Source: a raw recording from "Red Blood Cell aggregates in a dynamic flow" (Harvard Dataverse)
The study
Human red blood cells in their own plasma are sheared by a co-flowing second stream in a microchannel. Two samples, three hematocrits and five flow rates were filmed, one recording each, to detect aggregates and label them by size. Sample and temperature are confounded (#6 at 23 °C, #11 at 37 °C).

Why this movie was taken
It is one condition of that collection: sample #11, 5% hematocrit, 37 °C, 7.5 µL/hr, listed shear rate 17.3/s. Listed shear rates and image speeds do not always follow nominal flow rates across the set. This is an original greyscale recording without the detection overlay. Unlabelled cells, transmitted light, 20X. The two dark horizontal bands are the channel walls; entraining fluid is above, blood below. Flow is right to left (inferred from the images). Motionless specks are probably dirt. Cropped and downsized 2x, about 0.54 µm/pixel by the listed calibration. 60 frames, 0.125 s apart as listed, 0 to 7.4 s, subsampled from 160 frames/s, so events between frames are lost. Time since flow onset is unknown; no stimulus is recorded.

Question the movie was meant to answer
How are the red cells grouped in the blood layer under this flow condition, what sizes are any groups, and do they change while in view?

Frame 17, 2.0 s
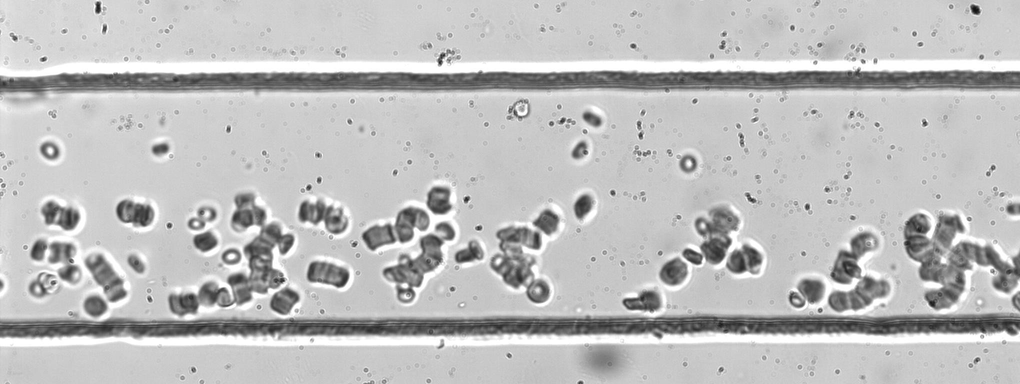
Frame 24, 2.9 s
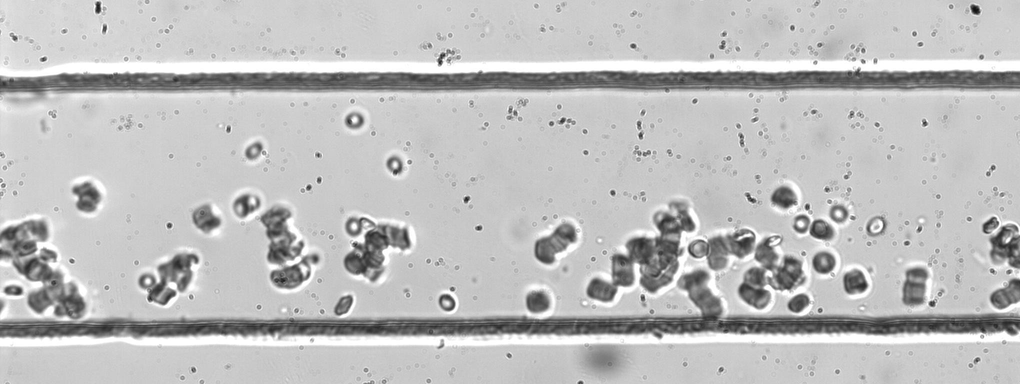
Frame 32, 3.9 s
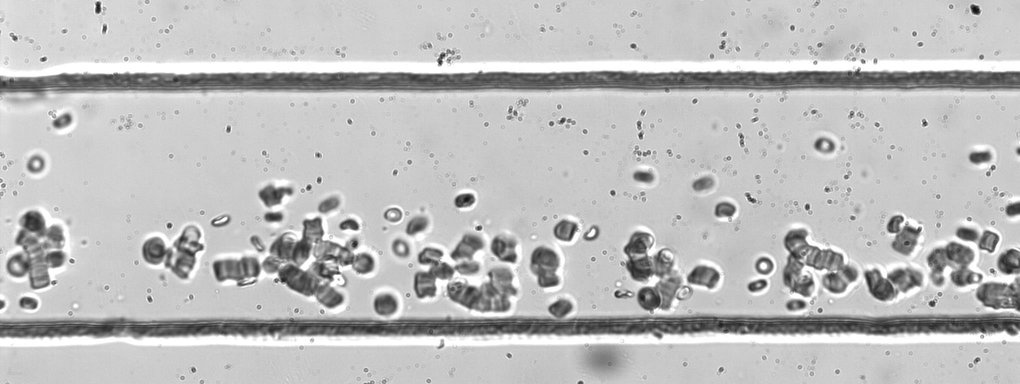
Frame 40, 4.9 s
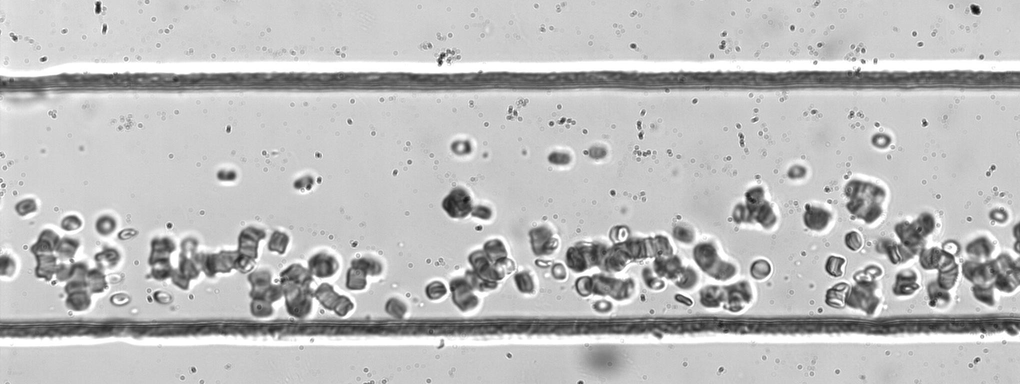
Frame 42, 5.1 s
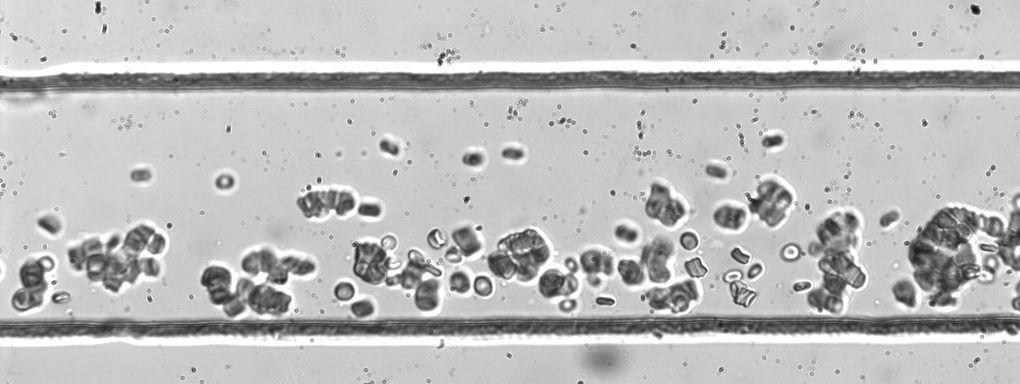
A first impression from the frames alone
A rouleau standing across the flow barely turns for about 0.75 s, suggesting weak in-plane shear and possible log-rolling in depth shear. Seen: from 3.1 to 3.9 s a banded, curved rouleau keeps its long axis roughly perpendicular to flow while crossing about half the view, tilting only modestly. Other stacks near the lower wall also look upright over several frames around 6.1-6.6 s. Established: an elongated particle lying along the velocity gradient rotates at nearly the full shear rate, so 17.3/s acting in the image plane should tip it within about 0.1-0.2 s. Inference: in-plane shear on this stack was well below the listed value, and the main gradient is probably through the depth. A stack lying across the channel would then be aligned with the vorticity axis and could spin like a roller, with unchanged banding. Depth shear could therefore load aggregates in a way the images hide, and stack orientation could act as a local shear gauge.

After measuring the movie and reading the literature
One upright cell stack barely turns in flow
One coin-stack of red blood cells stayed nearly upright across the flow for 0.75 s while another in the same recording tipped over within two or three frames, and cells in the same image row moved at very different speeds, so a single listed shear rate does not describe what each stack feels; whether such stacks roll like logs is untested.

Red cells in plasma form coin-like stacks. A stack standing across a flow that is faster on one side should tip over. Two decisive tests cannot be run here: orientation at the native frame rate, and velocity resolved through depth. A third, whether stacks roll, was tried and is not robust.

The observation holds for one stack, chosen by eye because it stayed upright. It is seen in 7 of 7 frames (26-32). It starts about 19 degrees off upright, stays near upright, and ends perhaps 10-15 degrees the other way (last value by eye). Its flat free end always points down, which argues against missed half-turns.

Turning is detectable at this frame rate. In overlapping frames a stack near the lower wall swung through upright at 31-38 degrees per frame. That is 1 of the 6 other stacks caught upright here, and the only one followed over more than one step; the rest moved 5-24 degrees in a single step, with mixed signs. At 5 uL/hr 1 of 5 upright stacks stayed within 13 degrees of upright in 12 measured frames; at 10 uL/hr 0 of 12 persisted for four or more frames, and 3 of 12 turned clearly against the majority sense. Staying upright is therefore uncommon, and turning is not a simple shear gauge.

Speed differs through depth. In one frame pair and the same rows, two thin cells moved 117 and 122 px while the stack moved 70; near the wall, cells in one row moved 51-52 or 24-29 px. The companion paper gives a 60 um depth and a shear rate averaged over time and length at mid-plane, while these clips show unsteady flow. So 17.3/s need not have acted in the image plane on this stack. That it sat off mid-depth under about 20/s of depth shear is an inference from an assumed parabolic profile. Attached cells may also have slowed it.

Rolling is untested in this movie. At 5 uL/hr one stack's appearance recurred about every 200 px in one analysis, but not in an earlier scan, and a second method gave 280 px; 5 of 21 tracks passed the same test, so it is too generous.

Known already: single red cells roll (PMC8767062), and the missing depth field is acknowledged (PMC5355999). The nearest paper, PMC6053157, reports no turning of individual stacks in the passages read; the linked 2017 paper was not available. What is left as new is small: one measured contrast between an upright and a turning stack, and a caution about using one listed shear rate.

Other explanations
1. Bracing or bulk of attached cells. Cells sit on the upper end throughout; another stack touches or overlaps from f28. A round body turns at about half the shear rate: about 24 deg/frame at the roughly 6.6/s implied by the near-wall control, about 60 at 17.3/s. It could slow turning but hardly explains 20-35 deg in six frames alone, unless local shear is also lower. The near-wall control is at another height and depth, so it does not measure shear at the target. 0.25 as the main part.
2. Hidden half-turns between sampled frames: against it, the always-down free end and the listed shear (0.03).
3. Mistaken identity: consistent shape and step f26-31; weaker in f32 (0.05).
4. Wrong listed shear, wrong timing or unsteady flow. Flow is unsteady, and listed values do not follow flow rate (record). Lowers the expected rate; does not explain different turning in overlapping frames.
5. In-plane speed maximum with no rolling. Not excluded.

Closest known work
Nearest, opened: PMC6053157, same group, set-up and sample; gives mid-plane shear and depth, admits overlap in depth, no turning of individual stacks in the passages read.
PMC5355999 (opened, passages): aggregates in a 100 x 40 um channel; states that the exact shear distribution cannot be obtained without the depth-direction flow field, and that aggregates could report shear (by size). Same caveat; no rouleau rotation.
PMC8767062 (opened, passages): single red cells tumble, flip-flop and roll with the axis perpendicular to the shear plane; single cells, viscous medium.
PMC8113559 (opened, word search, no match). PMC5869621 (not opened, abstract only): rods near a wall in shear. Jeffery turning and log-rolling are established knowledge, not checked in a paper here.
Left as new: the measured contrast between 1 persistently upright stack and 1 fast-turning stack in one recording, with same-row speed spread. The physics is not new.

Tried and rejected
Band cross-correlation and one-step patch matching: mixed depths and false matches; replaced by two-step tracking, where some row medians still mix depths. A suspected doublet overtaking the stack in f29-31 was not confirmed (74 px, ncc 0.60, second 0.55) and is not used. A bend change of the main stack (right f27-28, straight f29, leaning left f32) is too few frames and too crowded to show roll. The first recurrence control gave no output; a lighter one had duplicates and was replaced by distinct tracks with a significance test, which weakened the rolling case. Turning sense at 10 uL/hr is not uniform: 3 of 12 upright stacks turned clearly the opposite way (-14 to -22 deg/frame), so stack turning is not a simple in-plane shear gauge.
Could the data handling have produced it? Subsampling to 8 frames/s could hide fast turns, argued against above. The image is a projection through depth: out-of-plane tilt is unseen, overlap can look like contact, and same-row speed spread is itself a depth effect. Averaging does not enter the stack's own track, but does enter the listed shear. The stack was selected by eye for staying upright.

